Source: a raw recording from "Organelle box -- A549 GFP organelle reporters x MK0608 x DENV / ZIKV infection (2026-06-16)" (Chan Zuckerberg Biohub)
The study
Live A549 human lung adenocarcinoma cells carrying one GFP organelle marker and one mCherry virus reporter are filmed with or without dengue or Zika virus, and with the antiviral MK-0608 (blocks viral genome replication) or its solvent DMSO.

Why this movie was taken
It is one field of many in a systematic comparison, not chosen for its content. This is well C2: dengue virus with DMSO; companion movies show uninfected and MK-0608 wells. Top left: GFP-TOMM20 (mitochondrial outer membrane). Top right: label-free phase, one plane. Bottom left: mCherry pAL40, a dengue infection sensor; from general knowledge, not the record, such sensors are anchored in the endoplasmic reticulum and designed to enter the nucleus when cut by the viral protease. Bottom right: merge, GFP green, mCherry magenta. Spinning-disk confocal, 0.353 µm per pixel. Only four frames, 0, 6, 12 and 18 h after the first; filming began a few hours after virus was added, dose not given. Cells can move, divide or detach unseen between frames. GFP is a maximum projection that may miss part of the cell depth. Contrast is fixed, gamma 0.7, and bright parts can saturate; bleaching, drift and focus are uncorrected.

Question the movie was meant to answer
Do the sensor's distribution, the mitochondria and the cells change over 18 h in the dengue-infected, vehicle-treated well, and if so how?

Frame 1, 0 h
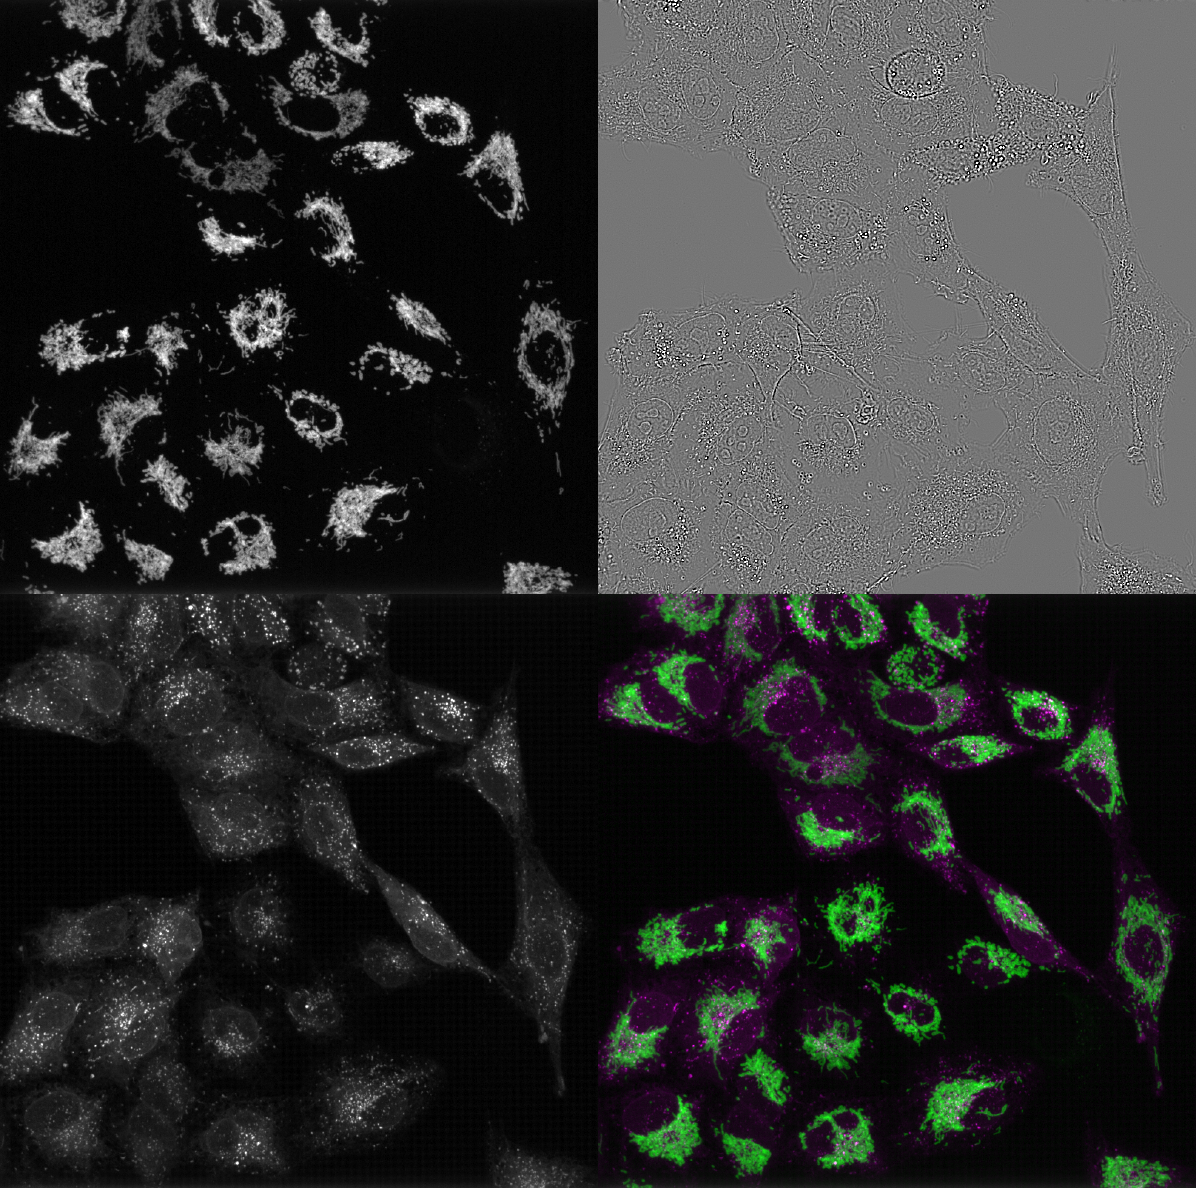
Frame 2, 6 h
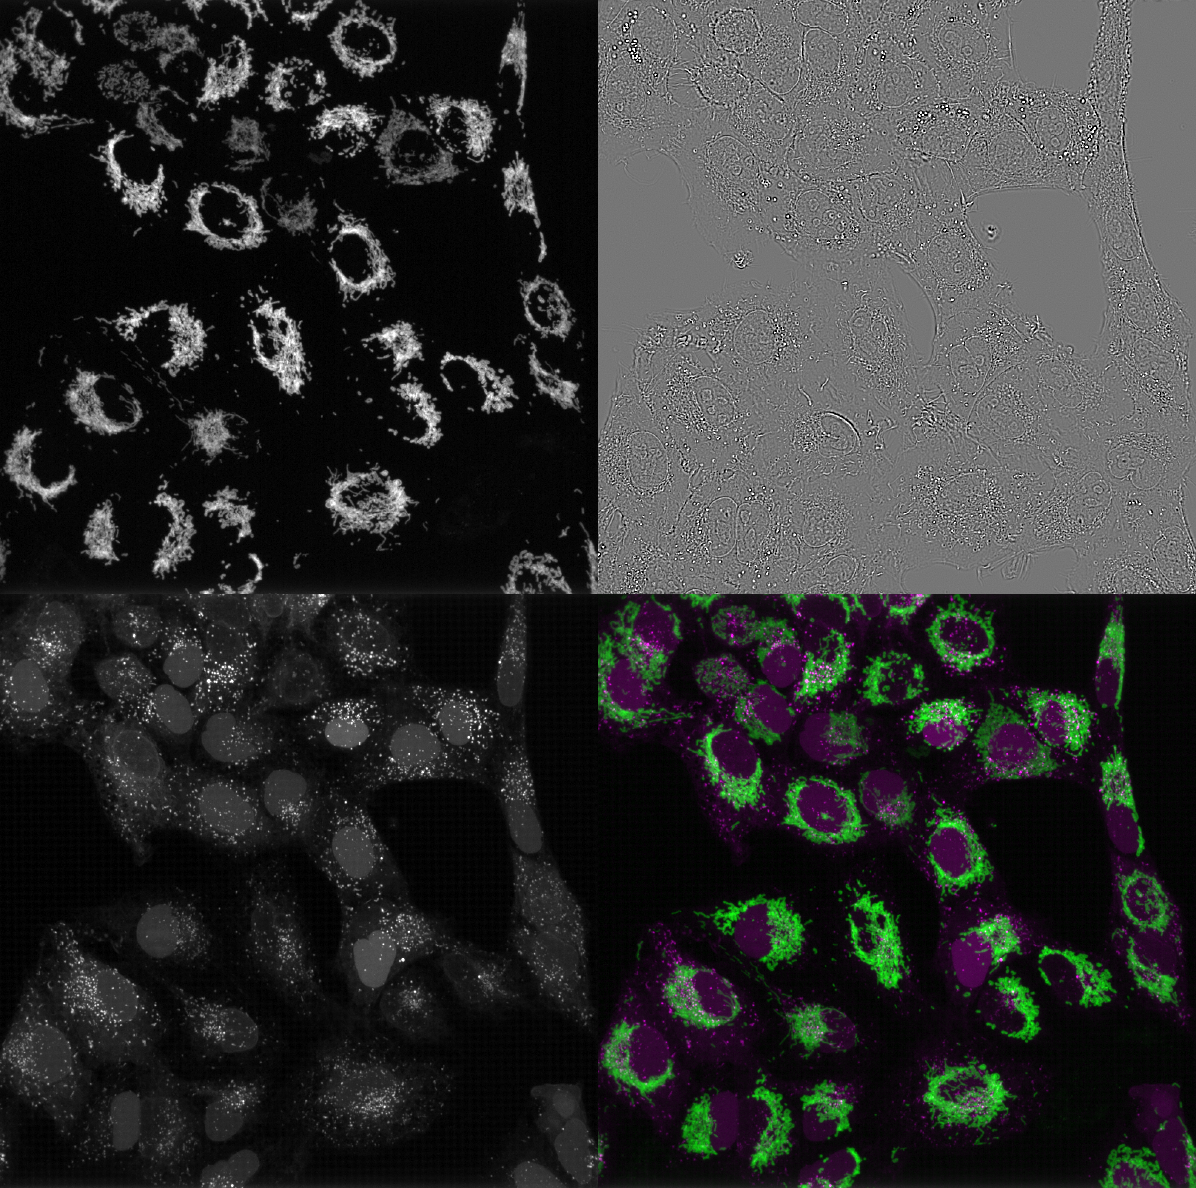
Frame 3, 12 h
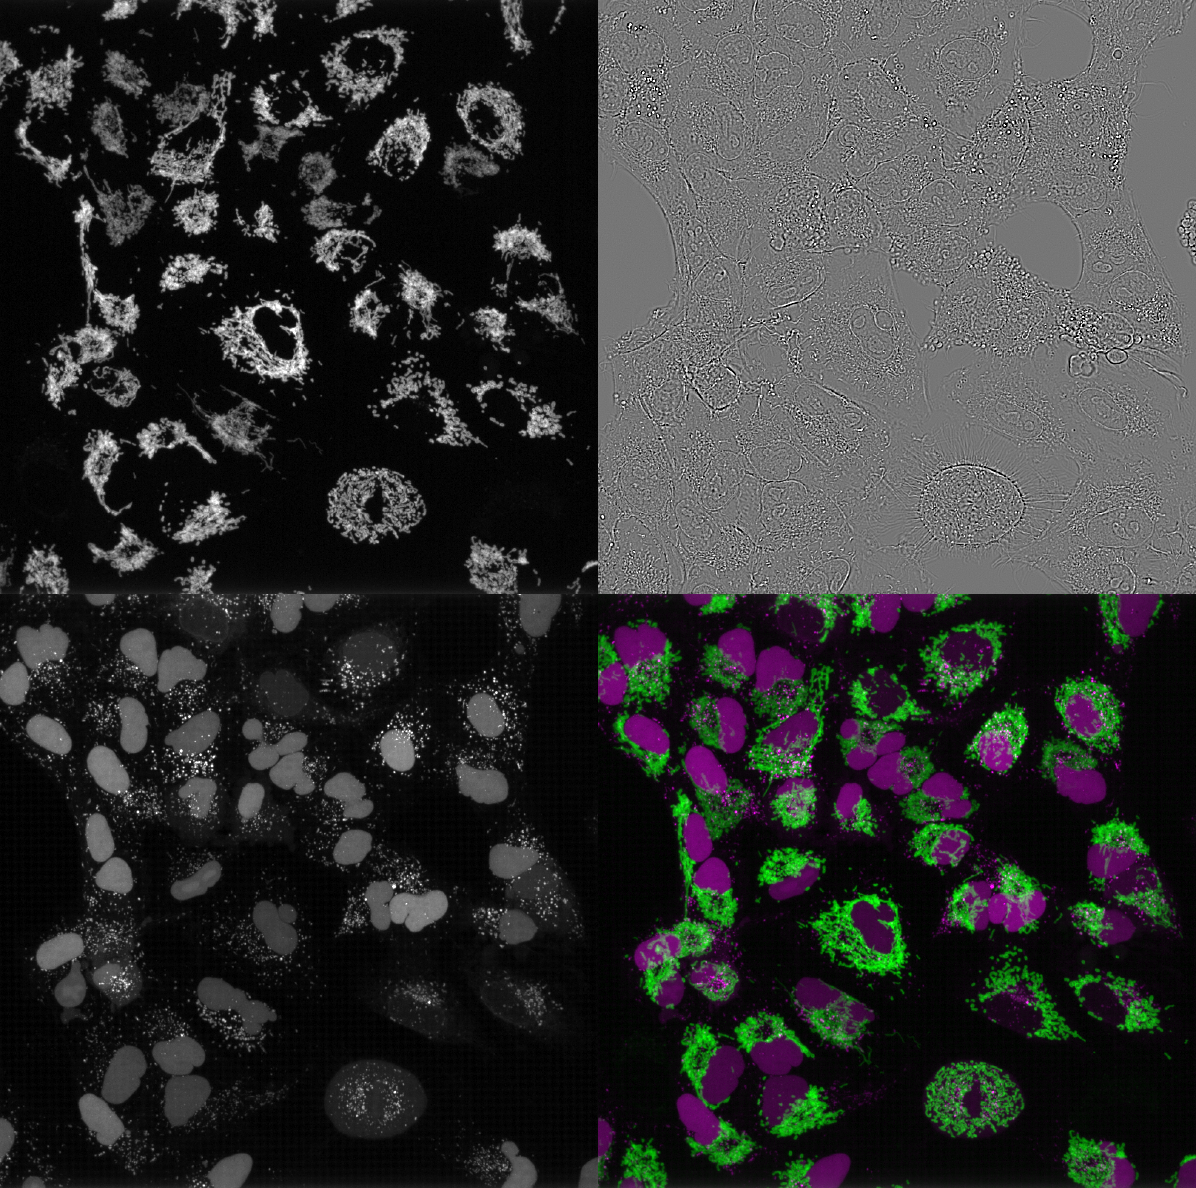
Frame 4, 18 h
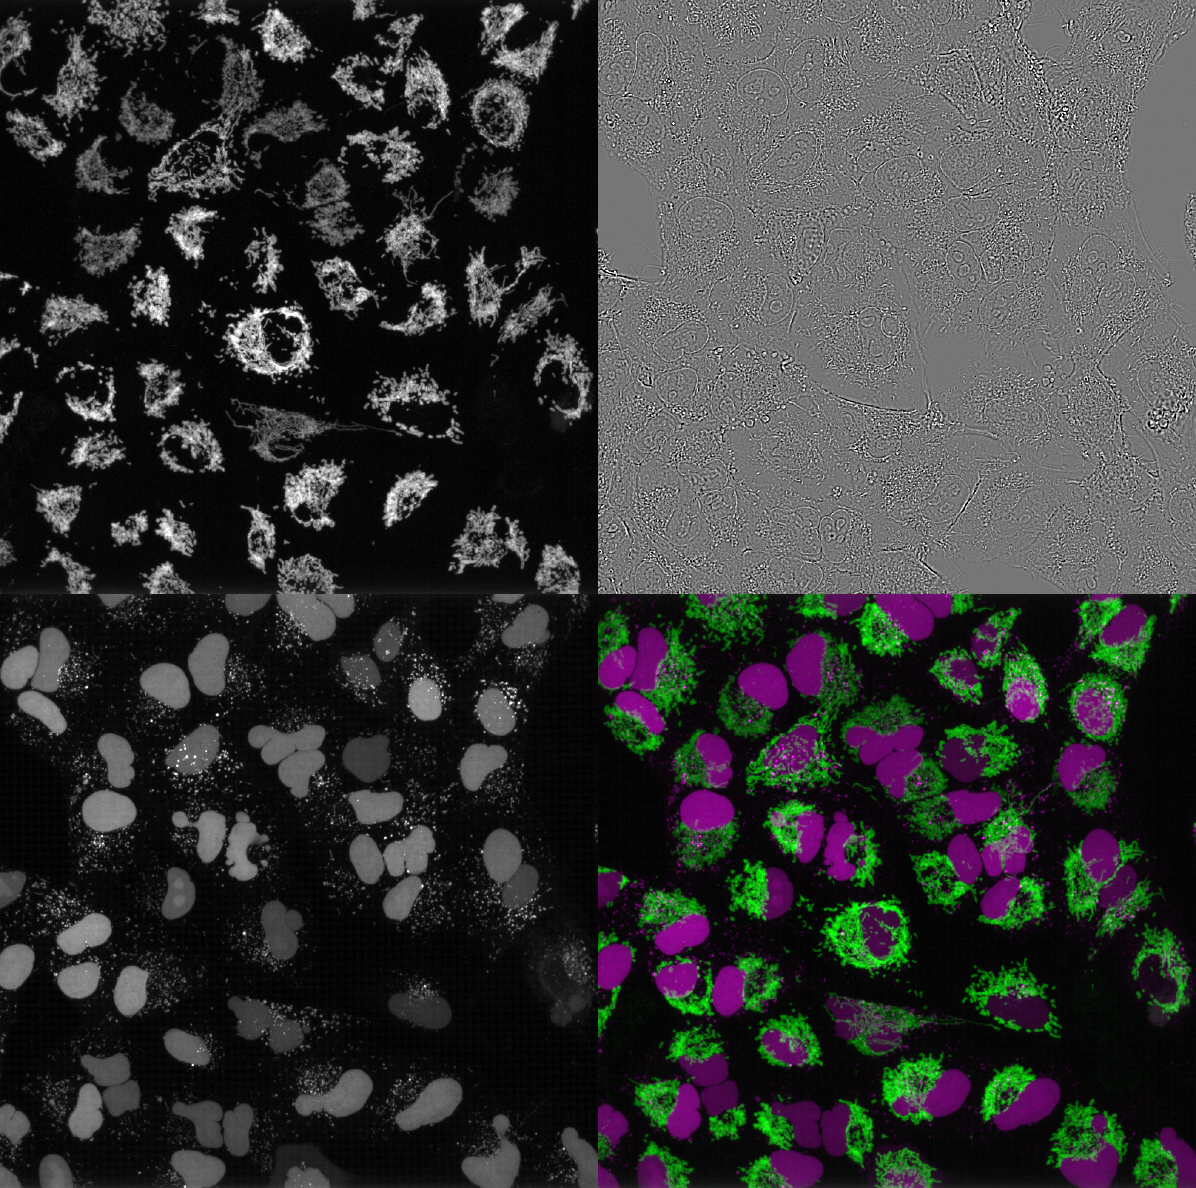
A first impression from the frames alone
Nuclei become indented, lobed or knobbly after the sensor has entered them. Seen: at 6 h most filled nuclei are smooth ovals, while at 12 and 18 h many are kidney-shaped, lobed or knobbly, so deformation becomes conspicuous after the first nuclear filling. Earlier notes found this far more often than in uninfected fields. Known: flaviviruses remodel perinuclear ER and cytoskeleton, and Zika virus builds a replication compartment beside the nucleus. Inference: a membrane mass, pulling cytoskeleton, weakened lamina or faulty nuclear reassembly after mitosis could each shape the nucleus. The sensor shows shape well only once it fills the nucleus, so earlier deformation may be under-detected.

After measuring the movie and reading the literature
Dengue-infected nuclei become dented toward the mitochondria
In one well of dengue-infected lung cancer cells, sensor-filled nuclei were dented or lobed in 7 of 37 cases at 6 h but 27 of 45 at 18 h, and the main dent usually faced the cell's mitochondria; whether infection causes this is untested.

First, what could not be tested: no sensor-independent nuclear outline, no matched blind count in uninfected cells, and no frames close enough to see a dent form. Infection as cause, and any mechanism, therefore remain inference.

A dengue sensor normally held in the endoplasmic reticulum fills the nucleus after infection and reveals its outline. In the main movie, filled nuclei at 6 h are mainly smooth ovals; at 12 and 18 h many are kidney-shaped, lobed or knobbly, and the nucleus singled out by the first reader is as described.

I scored 184 shuffled crops. Across three fields of one dengue, vehicle-treated well, deformed filled nuclei numbered 7/37 at 6 h, 18/33 at 12 h and 27/45 at 18 h; multi-lobed nuclei went from 0/37 to 13/45. Calling every unreadable 6 h nucleus deformed weakens this to p=0.036. In the MK-0608 well filling comes later; one field went from 2/14 at 12 h to 9/14 at 18 h, while the other reached only 4/14.

Mitochondrial signal was brighter at the dent side than opposite in 36/40 nuclei at 12 h and 35/43 at 18 h. But nearly convex nuclei show the same bias (5/5 and 8/9), some dents face away (8/52 at 18 h), and the angle test was not significant in the MK-0608 well (11/21). The direction may simply be ordinary polarity, since nuclei tend to hollow towards the centrosome (general knowledge); I did not measure it in uninfected cells.

The uninfected field shows mostly oval rims with one or two folded nuclei, but rims are faint and hidden by puncta on one side. Filled against filled is the stronger comparison, though limited by haze and hand-picking at 6 h.

Linked nuclei showed no average change from 12 to 18 h (9 down, 10 up of 43). The population shift lies mainly between 6 and 12 h. Mitotic-like cells, bright pairs and satellite nuclei keep a mitotic origin plausible for the lobed class. Projection could add false lobes by overlap, and could place mitochondria from another height beside a dent; sharp single concave outlines make it unlikely to explain the whole effect.

No paper accompanies the record. The nearest opened result is Zika in neural progenitors, with multilobed nuclei attributed to catastrophic mitosis and milder effects in other lines. I found no report of dented nuclei in dengue-infected A549 cells, in a limited search. The late deformation is real; an infection link is plausible; the mechanism is undecided. Comparing the archive's predicted nuclear channel across all wells is the cheapest next test.

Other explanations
1. Faulty nuclear reassembly or mis-segregation at mitosis: about 0.25 as main cause, likelier for multi-lobed nuclei. For: rounded mitotic-like cells, adjacent equally bright pairs of lobed nuclei, small satellite nuclei; Zika precedent in neural progenitors. Against: many single dented nuclei facing mitochondria. No mitosis-to-lobed history was counted.

2. Better visibility after filling: about 0.15 as the whole explanation. Unfilled rims are faint and hidden on the puncta side, where dents often lie. Against: already filled nuclei at 6 h scored 7/37. Haze and different sampling at 6 h keep this alive.

3. Crowding, culture age or phototoxicity, with normal nuclear polarity: about 0.15. The uninfected field also gets denser and its readable rims stay mostly oval, but it is one field read by eye.

4. Nuclear load of the released sensor deforms nuclei: about 0.1. Dim as well as bright filled nuclei are lobed by eye; dose not measured.

5. Early apoptosis: about 0.05. Nuclei are mostly not condensed and mitochondria not collapsed.

6. Projection or overlap. The record says GFP is a maximum projection and does not state the sensor's. Overlapping or tilted nuclei could create false lobes, and projection could place mitochondria from another height beside a dent. About 0.05 for the whole effect, since sharp concave single outlines are common, but some individual cases may be overlaps. Classes may have different causes, so these values need not sum to one.

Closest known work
Nearest opened: PMC9093132 (keyword passages). Zika virus in human neural progenitors induces multilobed nuclei, micronuclei and chromosome bridges attributed to mitotic catastrophe; multilobed in about 60-70% of infected versus under 10% of mock cells, reduced by roscovitine. Same: flavivirus, lobed nuclei, obvious from 12 h after infection. Differs: Zika not dengue, progenitors not A549, milder or near-normal in U-2 OS, Vero and HEK293. Left as new: dengue, A549, and the dent facing mitochondria, which I did not see in the passages read.

PMC10766649 (opened at keyword passages): SUN2, which links nucleus and cytoskeleton, supports Zika and dengue replication and cytoskeletal rearrangement; keyword search found no nuclear shape measurement.
PMC13288479 (opened, a check, no shape words found; abstract): Zika replication vesicles cluster on one side of the nucleus in A549 and other cells, and West Nile vesicles too. Same geometry, no nuclear shape.
PMC8699624 (opened, a check, no nuclear-shape passage found): microtubules and Zika viroplasm.
PMC13517270 (opened, a check, no match): Zika replication compartment beside the nucleus.
PMC9640912 (opened at keyword passages): dual ER/nuclear dengue sensor; supports sensor logic only.
PMC7354628 (not opened, abstract): dengue/Zika protease alters nuclear pore proteins.
PMC12968617 (not opened, abstract): vimentin cage in dengue and Zika infection.

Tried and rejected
First segmentation returned no output. Global solidity versus time was rejected because early outlines include cytoplasm and late ones merge touching nuclei. Automatic nuclear outlines in uninfected cells were unreliable; rims were inspected only by eye, unblinded. Steady deepening in the same nuclei was tested by linking 12 to 18 h and not supported: 9 down, 10 up of 43, p=0.67. Puncta as the dent-facing structure gave a weaker bias at 18 h (31/52; C2_9 alone 7/14). The mitochondrial bias as a special property of dented nuclei was not supported: nearly convex nuclei show it too.

